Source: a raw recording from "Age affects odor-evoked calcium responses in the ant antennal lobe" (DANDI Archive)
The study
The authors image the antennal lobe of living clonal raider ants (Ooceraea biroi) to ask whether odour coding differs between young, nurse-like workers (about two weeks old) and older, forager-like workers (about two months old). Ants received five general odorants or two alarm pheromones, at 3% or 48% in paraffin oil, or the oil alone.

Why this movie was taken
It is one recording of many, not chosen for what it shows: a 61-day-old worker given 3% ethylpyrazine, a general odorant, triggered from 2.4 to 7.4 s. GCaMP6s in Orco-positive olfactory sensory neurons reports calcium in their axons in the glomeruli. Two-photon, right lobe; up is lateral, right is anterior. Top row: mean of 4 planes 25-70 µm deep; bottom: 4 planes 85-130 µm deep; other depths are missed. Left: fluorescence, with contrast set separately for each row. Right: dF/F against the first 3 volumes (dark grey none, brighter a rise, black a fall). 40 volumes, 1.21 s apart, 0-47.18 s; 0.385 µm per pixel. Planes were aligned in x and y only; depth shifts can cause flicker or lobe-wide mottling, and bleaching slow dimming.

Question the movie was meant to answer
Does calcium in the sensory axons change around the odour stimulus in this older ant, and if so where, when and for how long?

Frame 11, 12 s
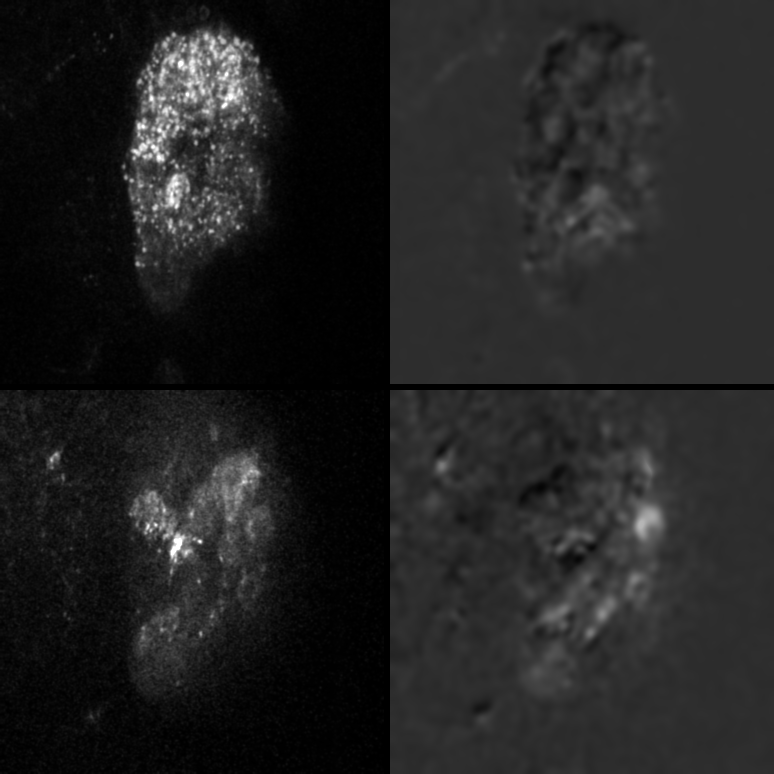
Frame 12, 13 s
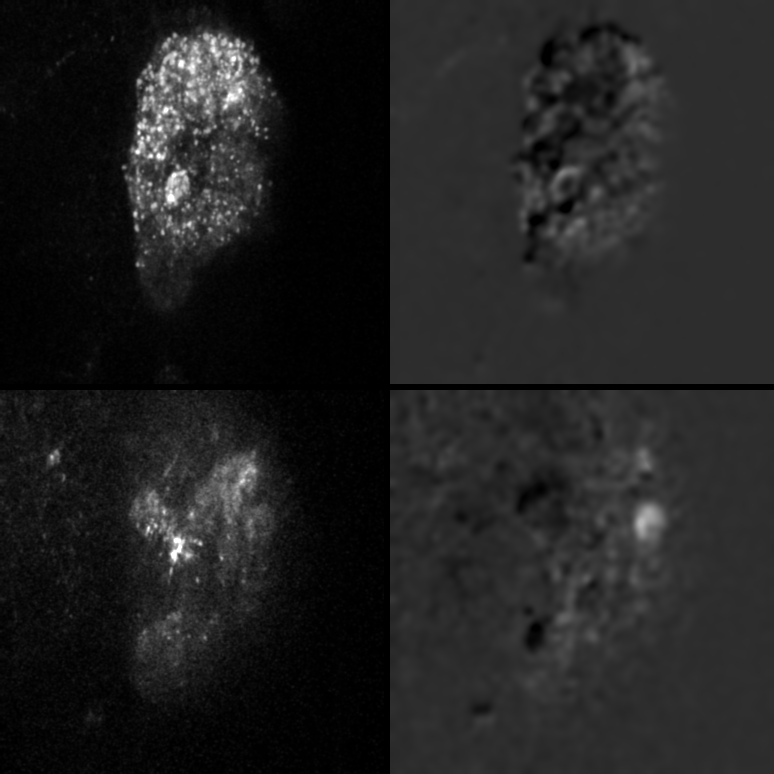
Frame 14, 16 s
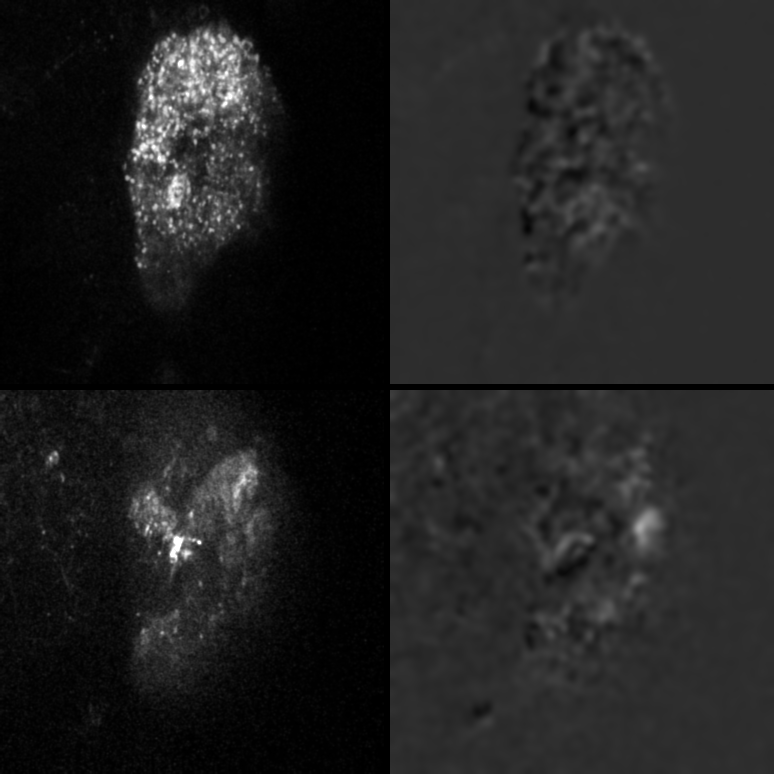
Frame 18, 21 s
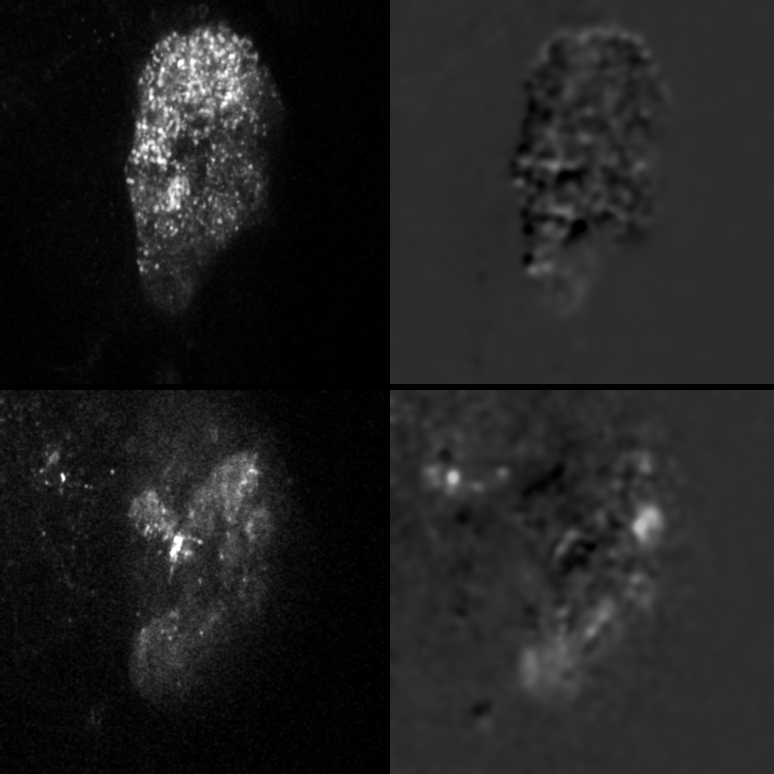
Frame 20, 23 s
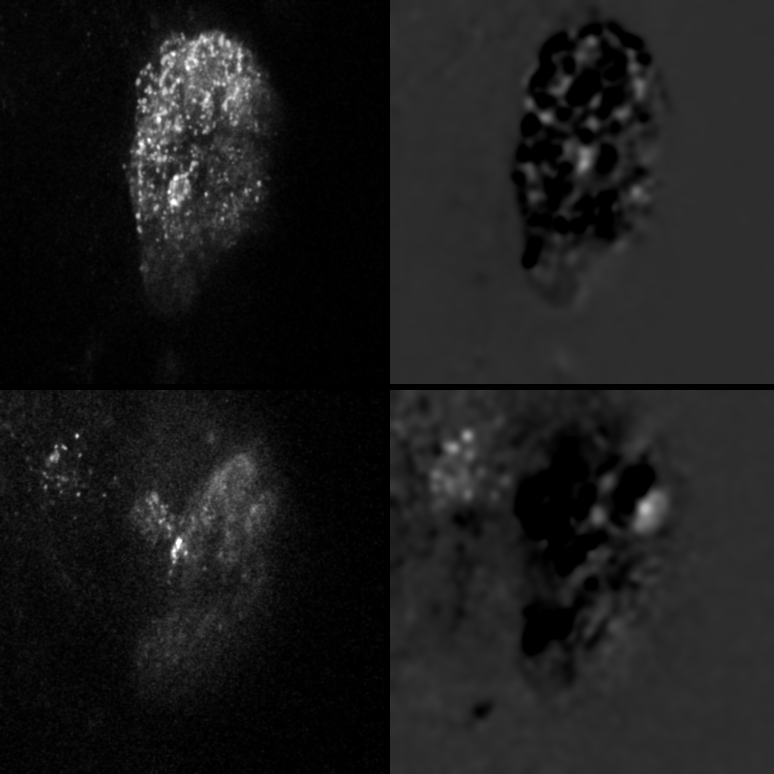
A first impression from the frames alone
One glomerulus-sized unit stays raised for almost 40 s after a 5 s odour trigger. Seen: the patch brightens at 7-8 s, stays compact and in place, and is about 50% above baseline at 15 s, when the tissue around it has nearly returned to its baseline arrangement (+7%). It is still 33-55% up over the last 10 s. Established: GCaMP6s usually decays over a few seconds, so the indicator alone should not hold the signal this long. Inference: sustained firing of one receptor type, odour lingering at the antenna, slow calcium clearance in aged axons, or local feedback onto the terminals. My notes record the same site responding in a second ethylpyrazine trial but not with propionic acid, which argues against a chance depth offset.

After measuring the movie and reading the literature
An ant smell centre stays active after odour
In one older ant, a tiny smell-processing spot brightened around the end of a 5-second ethylpyrazine puff and was still bright when recording stopped about 40 seconds later, in both of the two puffs examined but not in one puff of another odour; why it stays bright is untested.

Each glomerulus of the ant antennal lobe gathers axons thought to share one odorant receptor, so its time course shows how long one receptor channel stays on. The tests that would settle this finding (oil alone, odour measured at the antenna, depth registration, a young ant) could not be run with the movies offered.

What is seen holds up. In the deep row a 9 µm patch begins to brighten at 7.3 s, is half risen at 9.7 s and does not return to baseline. Relative to its surroundings it is 65% up at 8.5-22 s and 47% up at 36-47 s; random disks in the same lobe reach at most 30%. An oval outline not visible before the odour is visible from 10 s to the end. Movement at 23-24 s inflates the raw trace for several seconds, and lobe-wide changes explain 60% of it, but the plateau exists before the jump and after it.

The firmest result is the repeat: 2 of 2 ethylpyrazine trials in this one ant. In the second trial an automatic search ranks a patch first that registers within about 1 µm of the original and stays 76% above its surroundings to the end. In 1 of 1 propionic acid trial the site is flat or slightly down. Averaging four planes could distort the amplitude but is unlikely to give the same site twice.

Beyond this ant the evidence is weak. Under two other subject ids ethylpyrazine raises an anterior patch in 2 of 2 movies, but only one is outside the random-disk range at the end, and homology is unknown.

Persistence is also not special to this odour. In the same ant propionic acid holds one site up to the end and recruits another from about 13-16 s, beside a bright neighbour that stays in place. The alarm-alcohol patch fades, but that movie is confounded by movement.

The cause is therefore untested. The Methods give valve timing but no odour measurement, so lingering ethylpyrazine is a plain, sufficient explanation and the one I favour; the late recruitment with propionic acid speaks against a single shared odour time course. The more interesting alternative is a receptor slow to switch off. The nearest paper I opened reports minutes of firing in one Drosophila receptor neuron after brief odours and likens it to pyrazines at two others. What is left as new is an example in an ant. Ageing cannot be invoked.

The source paper integrates responses to frame 40 and notes one slowly declining response; I found no report of this one.

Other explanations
1. Slow termination at one receptor type, firing after the odour has gone (about 25%). For: some brief odours keep Drosophila Or42b neurons firing for minutes, and that paper likens this to pyrazine ligands of Or33a and Or59b. Against: no spikes or odour measured; 2 sites with long plateaus in 1 propionic acid movie show that persistence is not specific to ethylpyrazine.

2. Slow calcium clearance, an old or damaged preparation, or feedback onto terminals (about 15%). For: several sites in this ant have plateaus. Against: no direct test, and no young ant, so age cannot be assigned.

3. Depth shift (about 8%). For: depth motion is real, only every third plane is used, and lobe-wide components explain 60% of the trace in both ethylpyrazine trials of this ant. Against: rise before the 23 s jump, plateau after it, same site in a second trial, absent in 1 of 1 propionic acid trial.

4. Spontaneous plateau or response to airflow (about 7%). Against: half-rise at 9.7 s in both trials (thresholded onsets 7.3 and 6.0 s), and no rise with propionic acid, which used the same airflow. Oil was not tested here.

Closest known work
PMC4735300 (opened; nearest), Boyle et al. 2016: brief odours give receptor-specific tonic firing for minutes in Drosophila Or42b, and it cites pyrazine ligands of Or33a/Or59b as similar. Same: brief stimulus, long response in one receptor channel. Differs: fly, spikes, receptor identified. Left as new: only the example, i.e. ant, axon calcium, ethylpyrazine, one site in one ant, cause unknown.

Montague et al. 2011, J Neurosci, PMC3116233 ('Similar odorants elicit different behavioral and physiological responses, some supersustained'): known only from the reference list; could not be opened.

PMC5960692 (opened): prolonged calcium responses in some glomeruli of fly ORN axons after 10 s odours, with pulses checked by photoionisation detector. Same compartment; different species and odours.

PMC4994068 (opened): high odour dose gives firing for seconds after the pulse; lingering odour left open.

PMC11265976 (opened): the source paper; slower decline in one other glomerulus with 3-hexanone in old ants.

PMC13066794 (opened): lasting post-odour activity in locust projection neurons and mouse bulb; downstream of receptor axons in the locust.

The earlier Cell paper on this preparation could not be opened under the id I tried.

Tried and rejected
Chance depth offset: unlikely after the repeat at the registered site, the random-disk comparison and nuisance regression, but not excluded without depth registration. The raw doubling at 24-30 s as a second response: rejected, because the ring rises too and texture breaks down. Same-coordinate reading of the second trial: showed nothing, because the lobe lies about 18 px away. Persistence unique to this odour: rejected, because propionic acid has plateaus elsewhere. Cross-ant repeat: left weak, because sites were picked as the strongest patch, the fitted step is only 0.19 in each, lobe components explain 74% of one trace, and one is within the random-disk range at the end. 48% alcohol movie: far-lobe components explain 93%, the step is -0.08 and the patch drifts, so its kinetics are weak evidence. Preprint PMC13733831 on spontaneous activity: only its abstract, on pupae, was available.

Projection and averaging: the deep row averages 4 planes 15 µm apart, which can dilute a glomerulus or swap its sampled depth; 8-bit display values were converted back with the stated contrast and gamma. These could alter amplitude. They are unlikely to produce the same registered site twice.

